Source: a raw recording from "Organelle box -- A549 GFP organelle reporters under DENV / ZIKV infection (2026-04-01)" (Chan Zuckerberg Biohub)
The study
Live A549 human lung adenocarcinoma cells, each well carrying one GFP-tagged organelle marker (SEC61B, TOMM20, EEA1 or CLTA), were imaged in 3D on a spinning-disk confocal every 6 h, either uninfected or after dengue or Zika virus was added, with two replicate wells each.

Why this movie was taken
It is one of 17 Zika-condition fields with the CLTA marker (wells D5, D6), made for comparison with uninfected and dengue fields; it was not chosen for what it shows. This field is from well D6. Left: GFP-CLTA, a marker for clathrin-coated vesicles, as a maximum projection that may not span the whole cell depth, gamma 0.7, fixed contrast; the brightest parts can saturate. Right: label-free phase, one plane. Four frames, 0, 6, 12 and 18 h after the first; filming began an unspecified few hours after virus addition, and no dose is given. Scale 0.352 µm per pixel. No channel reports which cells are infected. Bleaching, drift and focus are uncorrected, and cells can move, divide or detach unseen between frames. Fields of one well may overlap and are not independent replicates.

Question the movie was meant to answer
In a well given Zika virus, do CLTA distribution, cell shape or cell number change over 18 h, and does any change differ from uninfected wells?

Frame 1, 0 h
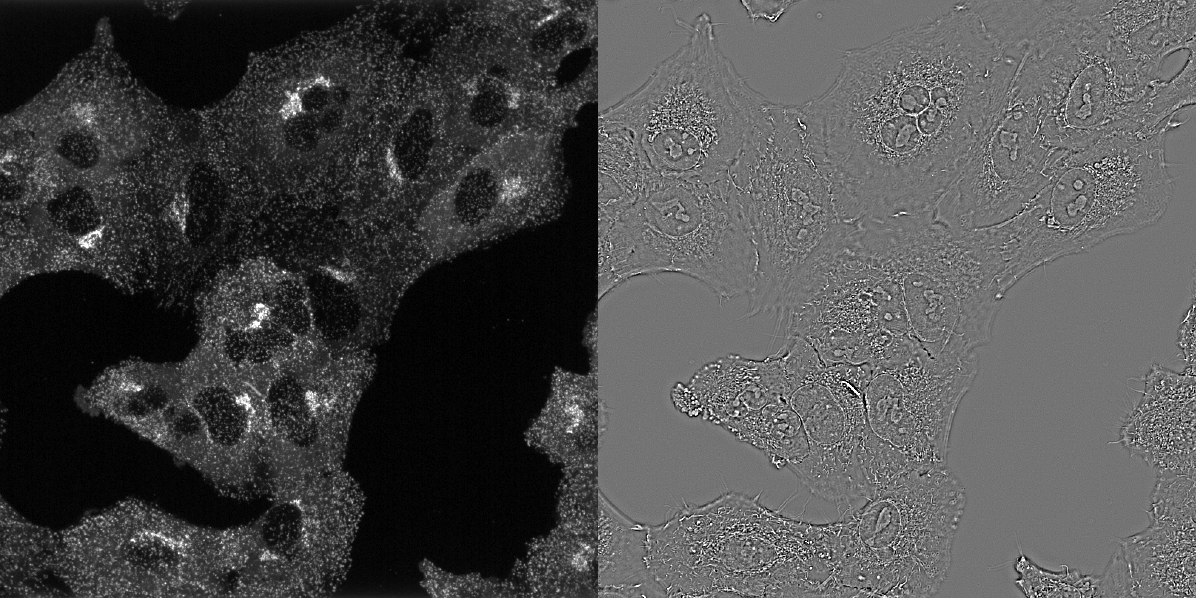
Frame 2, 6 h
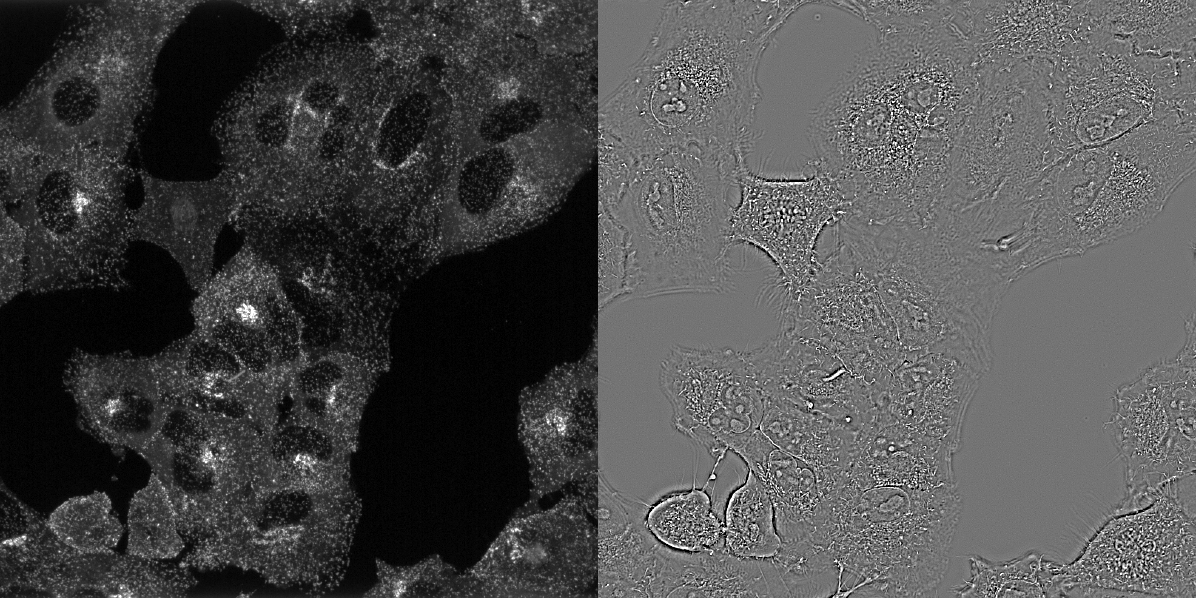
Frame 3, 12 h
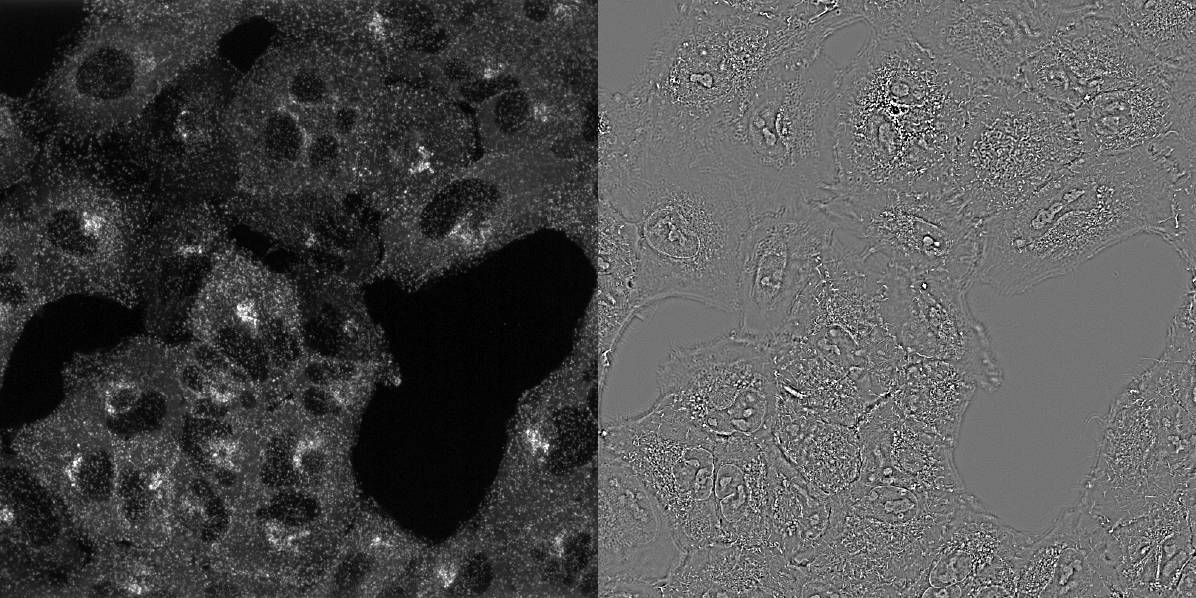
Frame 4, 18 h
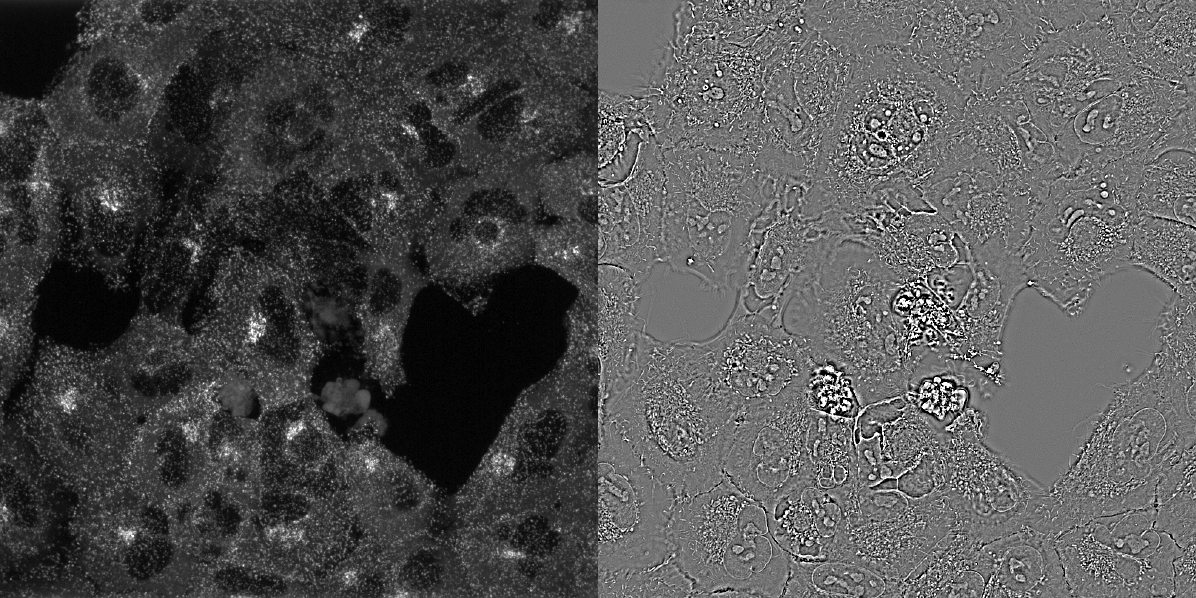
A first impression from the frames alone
Rounded CLTA-poor bodies rimmed by clathrin dent nuclei in at least three cells, at staggered times. Seen: from 12 h two cells hold a round, CLTA-poor body set in the hollow of a bent nucleus, with the clathrin patch curled round it. The cell above the gap has a patch beside a slightly dented nucleus at 12 h and a nearly closed ring in a strongly bent nucleus at 18 h. Known: in other human cells Zika gathers the ER into a compact perinuclear factory that bends the nucleus and displaces the Golgi. Inference: the trans-Golgi clathrin is pushed to the edge of such a factory, and the stagger would fit cells infected at different times. An enlarged centrosomal or Golgi zone is the main alternative. If specific, CLTA could serve as a live negative-contrast readout of infection.

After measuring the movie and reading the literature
Three cells: clathrin-rimmed bodies dent the nucleus
In one Zika-treated field, 3 of roughly 35 cells come to hold a round, clathrin-poor and granule-poor body about 5 to 14 micrometres wide in a dent of the nucleus, edged by the clathrin patch; this looks like the known Zika viral factory, but no infection marker was filmed and the controls do not yet prove that it is specific.

What is missing comes first. Nothing in these files marks virus, ER, Golgi or centrosome, so no test here can identify the bodies. My automatic detector found no enrichment in this movie over controls, and one uninfected candidate matched the bodies on every number measured. Specificity therefore rests on inspection by eye, imperfectly blinded.

The observation itself is sound. In 3 of roughly 35 cells, a bright clathrin patch beside the nucleus is followed by a round clathrin-poor body in a hollow of a bent nucleus, with the patch drawn round it as a crescent or ring: two cells by 12 h, the third by 18 h. The core is 0.24-0.47 of the rim and 5-14 um across. The phase panel adds a second channel: each body is a fine-textured disc poor in granules, with granules packed round it and no nuclear envelope or nucleoli. A maximum projection cannot create a dark core, though it could turn a cup into a ring. Cell B's body grew, if it is one cell; cell A's shrank and its rim faded.

By eye, the full combination was absent from two uninfected fields, one dengue field and both other Zika fields, with partial forms in the latter two. Three of about 35 cells against none of about 50 uninfected at 18 h is suggestive only (p about 0.07), and pooling all three Zika fields removes even that (about 0.28).

The best explanation, about 70%, is the Zika replication compartment. In SNB19 cells the virus condenses ER into a toroidal or spherical viroplasm, in 23% of cells at 12 h and 79% at 24 h, next to a bean-like nucleus, with Golgi both around it and at its core (PMC8699624). Mitochondria surround but do not enter factories in one glioblastoma line (PMC8435300), and main compartments in HeLa cover 50-300 um2 (PMC10754076); our 12 h discs are near 71 um2. This is resemblance, not identification. An ordinary Golgi zone in a notched nucleus or a non-viral inclusion would explain the pictures too.

What is left as new is narrow: clathrin as the marker of the rim, with a label-free disc, in three living cells; I found no report of it. The suggested live readout of infection is not supported. Staining matching wells, or looking for the same phase disc in the archive's SEC61B wells, would settle the ER question.

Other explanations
1. Ordinary Golgi/centrosomal zone in a notched A549 nucleus: about 17%. For: uninfected cells have clathrin patches in notches and small rings; one uninfected candidate, uninfected2_4 at 6 h (346,492), measures core/rim 0.26, 7.4 um, phase ratio 0.65, i.e. like the bodies, although by eye the measured dark spot lies beside a small ring under granules. Against: the other five uninfected rings measured have filled cores (0.62-0.69), and none looked like a large disc in a bent nucleus.
2. Another inclusion (aggresome, autophagic or stressed ER, not virus specific): about 10%. It would look the same here.
3. Nuclear lobe or micronucleus: under 3% for A, B and C; common among detector hits elsewhere, where phase shows an envelope and nucleoli.
4. Projection, focus or saturation artefact: under 2% for the body; a projection effect remains possible for the closed shape of the ring.

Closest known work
Nearest: PMC8699624 (opened in passages). Same: compact toroidal or spherical Zika viroplasm, bean-like nucleus, more cells at 24 h than 12 h, GM130 around it and at its core; dengue slower (48 h). Differs: SNB19 cells, fixed and virus-stained; no clathrin or label-free phase in the passages read, and live imaging was of microtubule tips.
PMC13517270 (opened in passages): Golgi on the surface and/or core; NS3 alone makes a similar structure.
PMC8435300 (opened in passages): factories ringed by mitochondria, Golgi barely visible; it cites Cortese 2017 as placing Golgi and trans-Golgi signal in the dsRNA area, which goes against a pure rim. Cortese 2017 was not opened.
PMC10754076 (opened): live ER imaging in HeLa, no clathrin in what was read.
PMC11578589 (opened in passages): cage-like perinuclear compartment.
PMC8648732 (opened in passages): GM130 expansion at 48 h with both viruses.
PMC11166935 (abstract only): label-free SARS-CoV-2 imaging.
Left as new: only the clathrin marker and the label-free disc, in three living cells.

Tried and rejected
Measurements that went against the reading:
- Detector hits at or above the lowest-scoring body (1.29), 12 and 18 h together: main 36, ZIKV2_3 27, ZIKV1_7 31, uninfected2_4 29, uninfected1_6 27, dengue 27. No useful enrichment; most hits I looked at were nuclei, debris or cell edges. At 0 and 6 h the main movie already had 31 such hits. The detector cannot give frequencies. The earlier detector was equally unspecific.
- The body measures (core/rim 0.24-0.47, phase ratio 0.46-0.76, 5-14 um) are also met by uninfected2_4 6 h (0.26, 0.65, 7.4 um), dengue 12 h at (540,240) (0.26, 0.38, 9.5 um; next to a nucleus, which may supply the smooth core), and three spots in other Zika fields: ZIKV1_7 (0.30, 0.61) and (0.37, 0.62), ZIKV2_3 (0.40, 0.58). ZIKV1_7 (50,301) and dengue (553,257) have dark cores but no phase disc (0.91, 0.92). So specificity rests on judgement by eye.
- My first draft said control rings always have filled cores; that holds for 5 of the 6 uninfected spots measured.
- A's body shrank, 9.5 to 5.3 um.
Scoring of 48 shuffled unlabelled tiles and of 48 shuffled top hits: the clear bodies were #9, #29 and #38, all main movie; #8 (ZIKV1_7) doubtful. I had already seen most fields, so this was not truly blind.
Nuclear bending was not quantified. A hand count of nuclei in phase failed because no more pictures could be shown.

